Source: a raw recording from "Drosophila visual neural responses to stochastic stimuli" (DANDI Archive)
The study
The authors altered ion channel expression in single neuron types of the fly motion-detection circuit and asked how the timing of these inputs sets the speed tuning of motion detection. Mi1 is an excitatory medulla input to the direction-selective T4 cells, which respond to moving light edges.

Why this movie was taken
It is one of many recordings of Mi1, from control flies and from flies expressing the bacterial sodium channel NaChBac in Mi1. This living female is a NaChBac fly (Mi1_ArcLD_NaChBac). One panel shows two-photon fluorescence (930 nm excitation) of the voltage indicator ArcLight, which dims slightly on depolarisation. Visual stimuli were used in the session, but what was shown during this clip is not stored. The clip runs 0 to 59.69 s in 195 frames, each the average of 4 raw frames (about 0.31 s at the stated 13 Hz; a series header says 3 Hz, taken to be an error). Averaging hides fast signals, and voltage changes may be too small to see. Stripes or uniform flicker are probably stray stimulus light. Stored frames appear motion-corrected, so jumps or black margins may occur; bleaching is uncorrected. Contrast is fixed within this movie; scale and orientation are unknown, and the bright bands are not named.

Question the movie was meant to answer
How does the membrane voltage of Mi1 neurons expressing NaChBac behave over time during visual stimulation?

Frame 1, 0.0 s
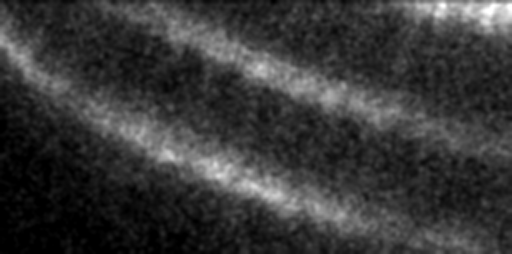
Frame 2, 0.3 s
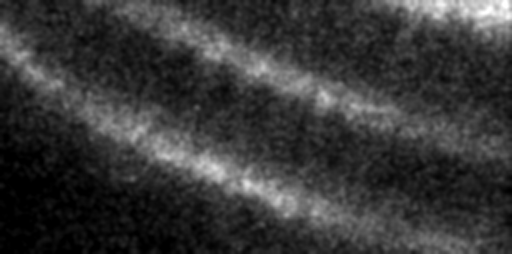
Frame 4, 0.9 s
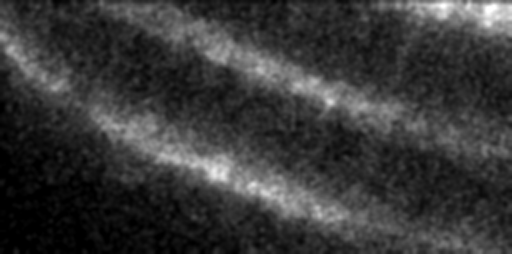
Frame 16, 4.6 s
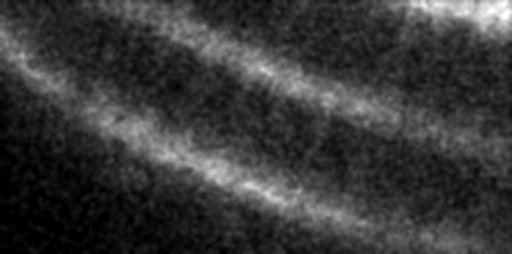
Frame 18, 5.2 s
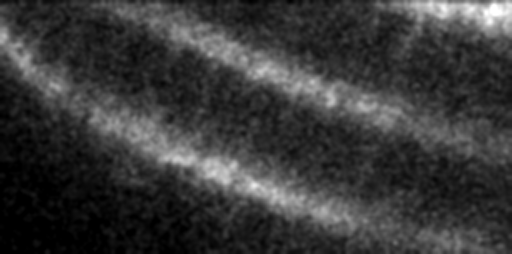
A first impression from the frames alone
NaChBac-expressing Mi1 arbors lack the slow, shared ArcLight swings seen in control clips. Seen: both complete layers stay nearly flat for a minute, varying by about 1.3% between averages, and no stretch dims and stays dim. The notes report swings of about 4-6%, often for a second or so and shared across columns, in three control clips, against 1.3-1.7% in this and two other NaChBac clips. Established: NaChBac is a slowly inactivating sodium channel, expected to amplify or prolong depolarisation. Inference: the simple expectation fails. Mi1 may sit in a depolarised, shunted state, may have compensated with other conductances, or may respond too briefly to survive averaging. A steady depolarised state would also look flat, because it would set the baseline.

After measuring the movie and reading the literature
Added sodium channel: smaller fly Mi1 voltage-reporter swings
In 3 of 3 control flies the voltage-reporter light from Mi1 visual neurons rises and falls by several per cent, while in 3 of 3 flies carrying an added bacterial sodium channel these slow swings are three to five times smaller; the two groups were also filmed at different magnification and sharpness, so the channel is not proven to be the cause.

Mi1 neurons relay brightness increases to the fly's T4 motion detectors; here they carry ArcLight, which dims on depolarisation. What could not be tested comes first: there is no stimulus record, no NaChBac clip matched to controls for zoom and depth, and no absolute voltage. The cause of the difference is therefore inferred.

What is seen: 3 of 3 NaChBac clips are nearly flat and 3 of 3 control clips swing. Total variation is 1.3-1.7% against 4.2-5.3%; slow variation is 3.2-5.0 times smaller. A control trace injected at quarter size into the flat movie was recovered at r=0.61. The NaChBac clips keep a nearly white 1.3-1.6% fluctuation, so the swings are reduced, not shown to be absent.

The control swings are probably voltage, at least in two of three controls. They scale with label brightness, without the offset expected from stray light. Two recordings overlapping in raw frame number, 2232 and 2231, rise and fall together (r=0.60) within two averaged frames of the predicted lag (all-lag p 0.011), while their movements do not match. A repeated stimulus sequence explains this; random laser or focus drift does not. The third control, 3371, could not be tested, and it and 2232 have patchy gains that suggest some movement. The match spans only about 18 s.

The simplest reading is that NaChBac-expressing Mi1 responds less. Against it, NaChBac fields have lower zoom and blurred layers. Blurring controls does not remove their swings, and declaring half their light static leaves about 1.5-1.9%, above the NaChBac level; stronger dilution or poor indicator targeting remains possible. NaChBac 2899 shares raw frames with two controls and contains no copy of them, although 20% would have been found; that fits damping, but equally a different stimulus or altered filter. Averaging four frames could also hide responses that had become faster. An early sign that local signals were alike in both groups disappeared once noise was excluded. With three flies per group the smallest two-sided permutation p is 0.1.

Shunt, compensation and steady depolarisation cannot be separated. The nearest known work I opened, PMC12487611, already shows NaChBac lowering excitability in Kenyon cells, with normal input resistance; only the cell type and the voltage indicator are left as new. The source paper could not be opened; its abstract reports altered dynamics.

Verdict: a real difference between these six clips; damping by NaChBac is plausible, unproven, and a new case of a known kind. Decisive test: full unaveraged files aligned to the stimulus, at matched zoom and depth.

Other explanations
1. Optical, depth or indicator difference (about 0.3). For: NaChBac clips show wide, blurred bands at lower zoom; dim/bright 0.29-0.38 versus 0.12-0.15. Against: blurring controls leaves 4.1-4.7%; making half their light static leaves slow SD 1.47-1.85%, still above 0.76-0.94%. Three- to fivefold dilution, or poor membrane targeting of ArcLight, would be enough and is not excluded.

2. Different stimulus during the clips (about 0.15-0.2). For: not stored. NaChBac 2899 shares raw frames 2129-2642 with control 3371 and 2661-2908 with 2232, stays at 1.3-1.4% versus 3.8-4.8% and does not follow them (p 0.45, 0.44). A copy at 20% would have been detected with power 1.00 and 0.95. This cuts both ways: either attenuation is below about 20%, or the stimulus, timing or filter differed.

3. Stray stimulus light in controls (0.05). For: locked. Against: multiplicative.

4. Movement or focus as sole cause in controls (0.05-0.1; least excluded for 3371). For: patchy gains, jumps in 2232. Against: shift regression; sharpness unrelated to brightness (r -0.08 to 0.01).

5. Column signals averaged away in wider NaChBac fields (0.05). A check first suggested similar local residuals (2.0-2.3% NaChBac versus 2.4% in 2231, 12 px), which spoke against my reading. With white noise excluded, local signal is 0.1-0.7% versus 1.6-4.9%, so that similarity was probably leaked noise.

6. Steady depolarisation: compatible, untestable without absolute voltage.

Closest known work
Nearest, opened in passages: PMC12487611. NaChBac in Drosophila Kenyon cells unexpectedly decreases excitability, suppresses spikes and reduces odour-evoked calcium; loss of endogenous Para and depolarisation block are implicated; input resistance was normal. It also cites cases where NaChBac acted like silencing or hyperpolarised rest. Same: ectopic NaChBac with lower activity in fly neurons. What is left as new: the cell type (Mi1) and a voltage indicator, in 3 flies with confounded imaging. Its normal input resistance is no support for a shunt. No match for the source authors or T4.

PMC8891015 (opened in passages): patch recordings show Mi1 potential follows luminance in white noise; supports stimulus-driven swings. No NaChBac in the passages read.

PMC13039246: search entry only, not opened. PMC9474608 (source): could not be opened.

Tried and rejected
- Attenuated copy of the control trace in NaChBac 2899 at matching raw frames: not found (p 0.45 and 0.44), with power 0.76 and 0.41 at 10%, 1.00 and 0.95 at 20%.
- Repeated stimulus segments in all 15 pairs at any lag: only 2232-2231 stood out.
- Local-tile split-half measure of a check: replaced by the lag-1 measure of a check because it probably leaked photon noise.
- Top-right strip of the main movie: SD 3.18%, slow 1.38%, an exception to the flatness; it lies on the frame edge where registration margins enter, so not read as voltage.
- A check failed on a print format; rerun as a check.

Processing: each frame is the average of 4 raw frames and each clip is 780 of ~8,500 raw frames. All six were treated alike, so averaging alone does not create the difference, but it hides fast responses; a shift of NaChBac responses to faster times could look like lost slow signal. Excerpts come from different times, so clip choice could contribute. Display contrast was inverted; upper clipping is ~0.03%, lower clipping 2-3% of pixels, outside the bright mask.

